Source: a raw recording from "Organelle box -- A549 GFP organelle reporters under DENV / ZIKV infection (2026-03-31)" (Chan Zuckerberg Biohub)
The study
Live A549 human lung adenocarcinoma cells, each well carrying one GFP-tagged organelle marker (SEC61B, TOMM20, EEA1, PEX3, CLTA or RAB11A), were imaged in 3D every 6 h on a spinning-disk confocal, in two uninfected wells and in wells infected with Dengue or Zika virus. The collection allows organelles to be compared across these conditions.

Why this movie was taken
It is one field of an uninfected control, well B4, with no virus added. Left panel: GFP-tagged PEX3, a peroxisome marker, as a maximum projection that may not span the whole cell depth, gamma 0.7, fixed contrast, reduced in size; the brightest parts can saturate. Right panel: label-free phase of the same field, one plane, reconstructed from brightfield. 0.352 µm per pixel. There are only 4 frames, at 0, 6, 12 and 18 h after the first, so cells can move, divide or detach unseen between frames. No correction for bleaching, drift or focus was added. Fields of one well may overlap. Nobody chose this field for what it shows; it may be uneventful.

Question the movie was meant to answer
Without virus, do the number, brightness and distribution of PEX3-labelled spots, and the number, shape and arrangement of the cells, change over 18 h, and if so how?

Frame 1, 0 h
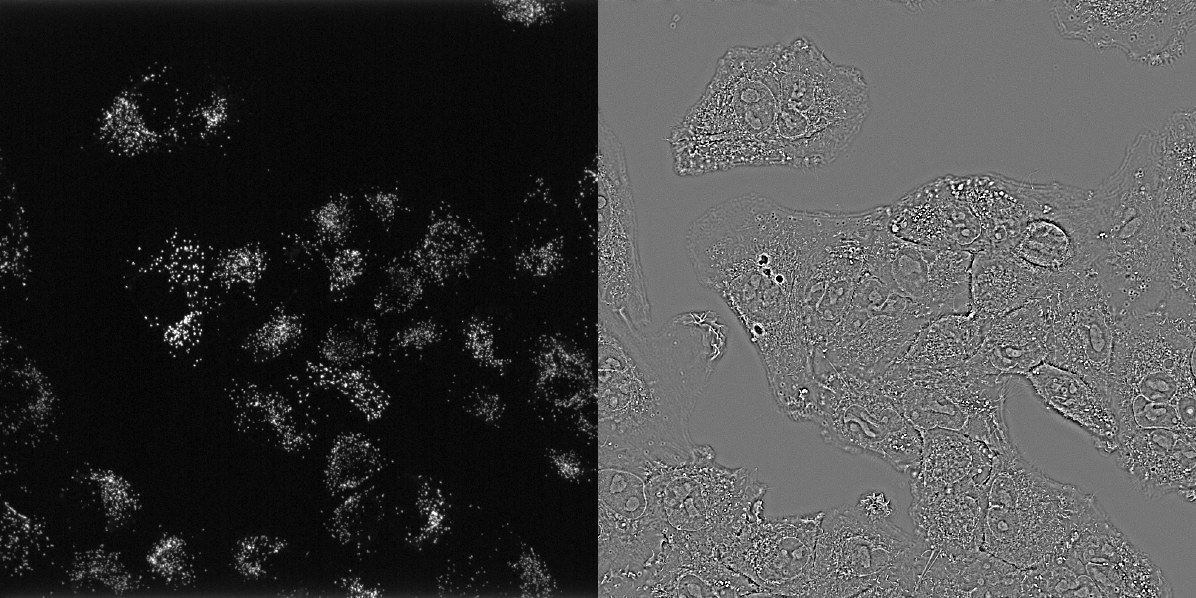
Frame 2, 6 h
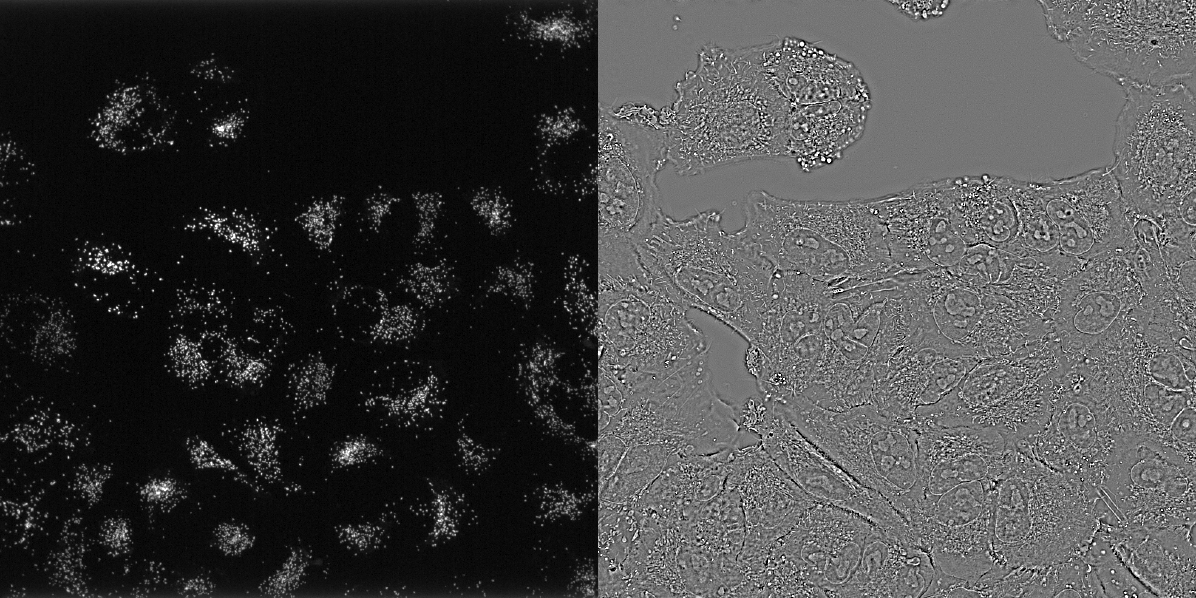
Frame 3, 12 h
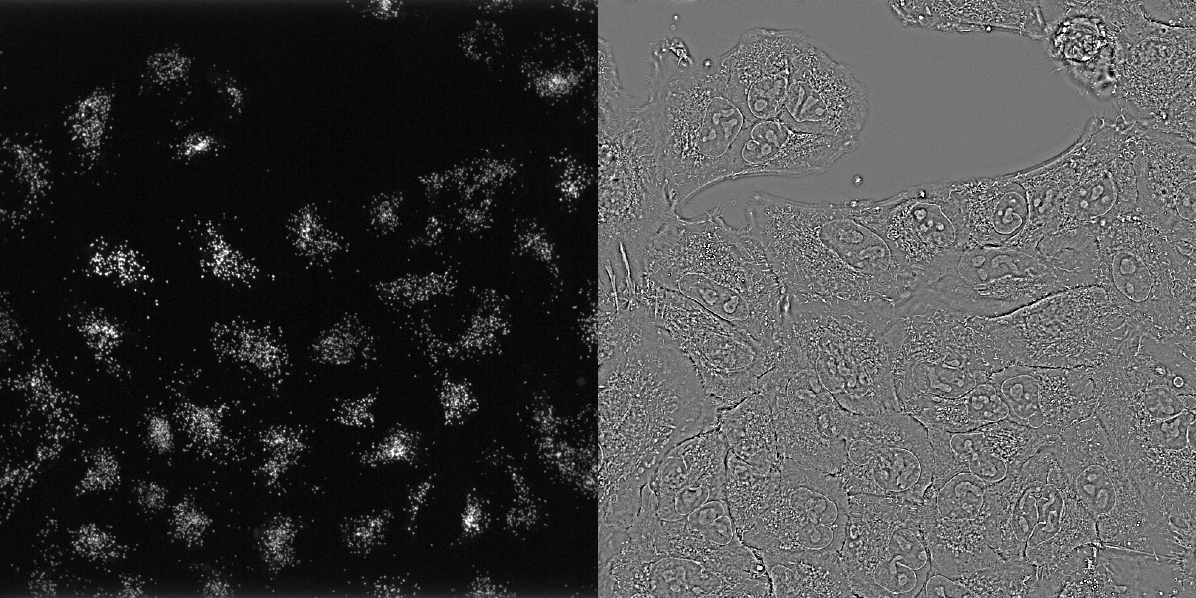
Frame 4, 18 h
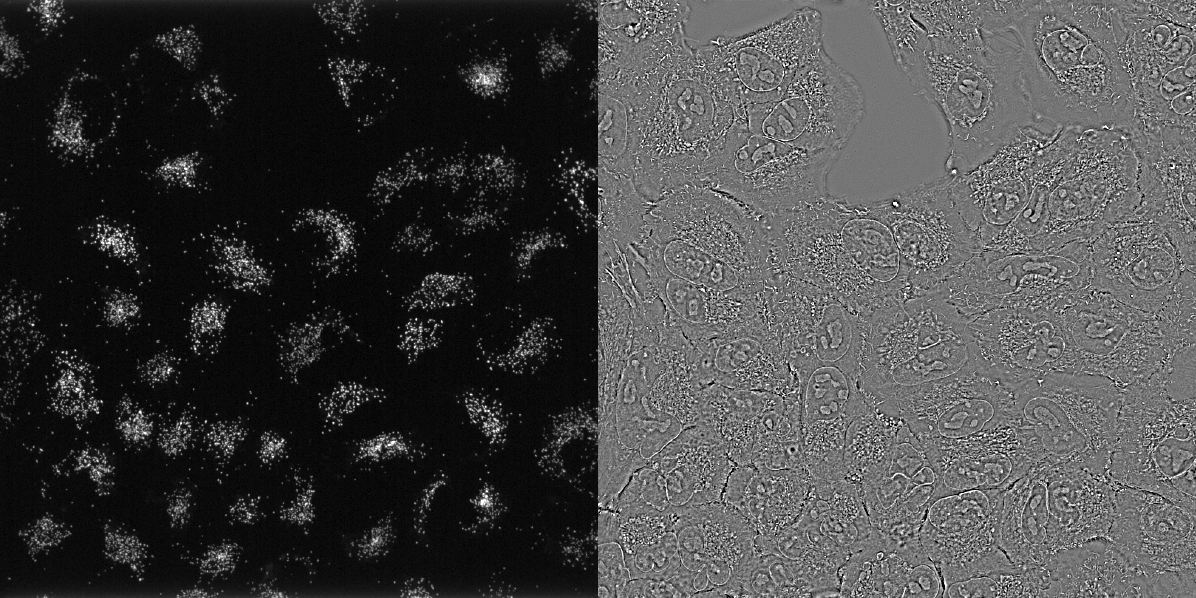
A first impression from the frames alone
A high PEX3-GFP-per-spot state seems to persist for hours, then diverges between two possible sisters. Seen: one cell at 0 h has sparse puncta about twice as bright as the field's median. At 6 and 12 h two neighbours carry such puncta and together hold about as many as that cell did. At 18 h one stays bright, while the other has dimmer, more numerous puncta and little change in summed signal. Inference: a parent may have passed its bright peroxisomes to both daughters, with later fission or cluster dispersal in only one. The conserved sum argues against simple PEX3 loss. Peroxisomes are known to multiply by DRP1-dependent fission and to be shared at division. The division is unseen and identity across 6 h is uncertain.

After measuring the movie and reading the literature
Bright peroxisome cells persist; no sister divergence shown
In lung cancer cells without virus, some cells keep brighter-than-usual peroxisome spots for six hours, but these four frames cannot show that two bright neighbours are sisters, and the claimed late split between them is within measurement error.

The reader's lineage and fission claims cannot be tested with four frames 6 h apart and a projection that may miss part of each cell. What can be tested is the brightness of peroxisome spots, and there the reader was half right.

The bright cell is real. At 0 h the broad edge cell has spots 2.4 times the field median, the strongest of the field, also for well-separated spots. It holds 57 of 143 near-saturated pixels, so the display understates it. At 6 and 12 h two neighbours near its place rank first and second of 36 and 39 cells, at 1.9-2.7 times the median.

Their descent is open. A second fairly bright cell stood beside the edge cell at 0 h, its peroxisomes where the upper neighbour's lie at 6 h. It matches that neighbour (KS p=0.22) better than the edge cell does (p=0.008), but it also matches other cells. If the edge cell did not divide, over 40% of its spot signal vanished. Each lineage gets about 40%. The similar sum is weak support: a third or more of nearby cell pairs come within 25% of it, and the two candidates exceed it by 22-35%.

The divergence does not survive measurement. Both cells dimmed from 12 to 18 h, by 24% and 30%. Their ratio changed 1.08-fold, interval 0.78-1.48, and included no change in 5 of 5 detector settings. Nearly four in five of 76 neighbouring pairs change at least that much. One fact goes the other way: the upper cell's fall is among the lowest 3 of 116 tracked steps, at nearly constant total. A real change in that cell is possible; a change in it alone is not shown.

Rank persistence repeats in 5 of 5 PEX3 movies (Spearman 0.58-0.85), though only a quarter of cells could be matched, which favours cells that moved little. It fades: all 8 bright steps stayed above 1.25 times the median, 2 above 1.5. One bright cell in another field went from 92 spots of median 2185 to 133 of 1639 over 12 h at similar total, with no division seen. A fresh mitotic pair already differed 1.5-fold, so height, focus or unequal sharing can mimic divergence.

Equal sharing of peroxisomes at mitosis is published, as is persistence and slow sister divergence of gene activity. No paper accompanies the record. What remains is a modest, expected persistence of PEX3-GFP brightness in A549 cells; its cause is untested.

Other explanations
1) F divided between 0 and 6 h into L and T (about 40%; compatible with the reading above). For: F's spots resemble T (KS D 0.21) and L (D 0.17, p=0.10) more than B1/B2 (D 0.44-0.51); F's signal is near twice that of L. Against: no mitosis seen; T differs from F (p=0.008); rough nuclear areas 374 um2 to 325 and 328 um2, not near half (eyeballed ellipses, a check, uncertain).
2) T is F's 0 h neighbour N (93 spots, median 1765) and F became L, alone or with B1 (about 40%). For: N's spots lie where T's do at 6 h; N matches T (KS p=0.22). Against: N also matches L and R (p=0.13, 0.28), so the match is not specific; F's summed spot signal would fall from 394k to 223k unless F also divided; N's nucleus would have to move about 20 um.
3) The similar sum as proof of descent: weak. 33-40% of cell pairs within 140 px in three movies at 6 h sum to within 25% of F (automatic outlines give smaller sums than hand outlines, so a rough null).
4) Fission or cluster dispersal in T only (about 10%). For: T's large drop at constant sum with a count rise of 19 (105 to 124). Against: the count change is about counting error; L dimmed too; L/T change includes 1.
5) Projection depth, flatness, saturation, display reduction: could produce part of it. A fresh mitotic pair (uninfected2_6, 6 h), rounded, reads 57 spots/median 679 and 80/1015: sisters can differ 1.5x at once, by height or true partition. Field-wide focus or bleaching is unlikely (field median 1023-1109).

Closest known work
Nearest: PMC2633614 (opened): peroxisomes cluster at spindle poles in HEK293 and HeLa (late mitosis only in NIH3T3) and are shared about equally. Same: inheritance by mammalian daughters. Differs: mitosis was watched; the passages read give no hours-long brightness per spot. Left as new: only the hours-long rank persistence of PEX3-GFP spot brightness in A549, an expected result.
PMC6418128 (opened): mouse ES cells; expression levels persist, pass to daughters and sisters diverge gradually. Differs: transcription reporters, tracked lineages.
PMC4046565 (opened): peroxisome number fluctuations in budding yeast from de novo synthesis and fission. Differs: snapshots, yeast.
PMC4172262 (opened for keyword passages; abstract seen): ER-targeted PEX3 is continuously imported into existing peroxisomes, so brightness need not track fission.
PMC9377713, PMC9221819 (not opened; openings): PEX11B/FIS1/MFF/DRP1 fission.

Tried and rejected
Crowding as the cause of F's brightness (isolated-spot test): rejected. Detector choice: divergence null in 5 of 5 settings. Field-wide bleaching or focus as the cause of T's dimming: rejected. Neighbour similarity as evidence of kinship: p<0.05 in 7 of 20 frames, uncorrected, not decisive. Spot-distribution matching to identify daughters: cannot separate the lineages. 'Only ordinary drift': narrowed, because T's drop is in the lowest 3 of 116 steps. Not possible here: lineage tracking, full-depth integration, second marker. Not done: nuclear contour segmentation.

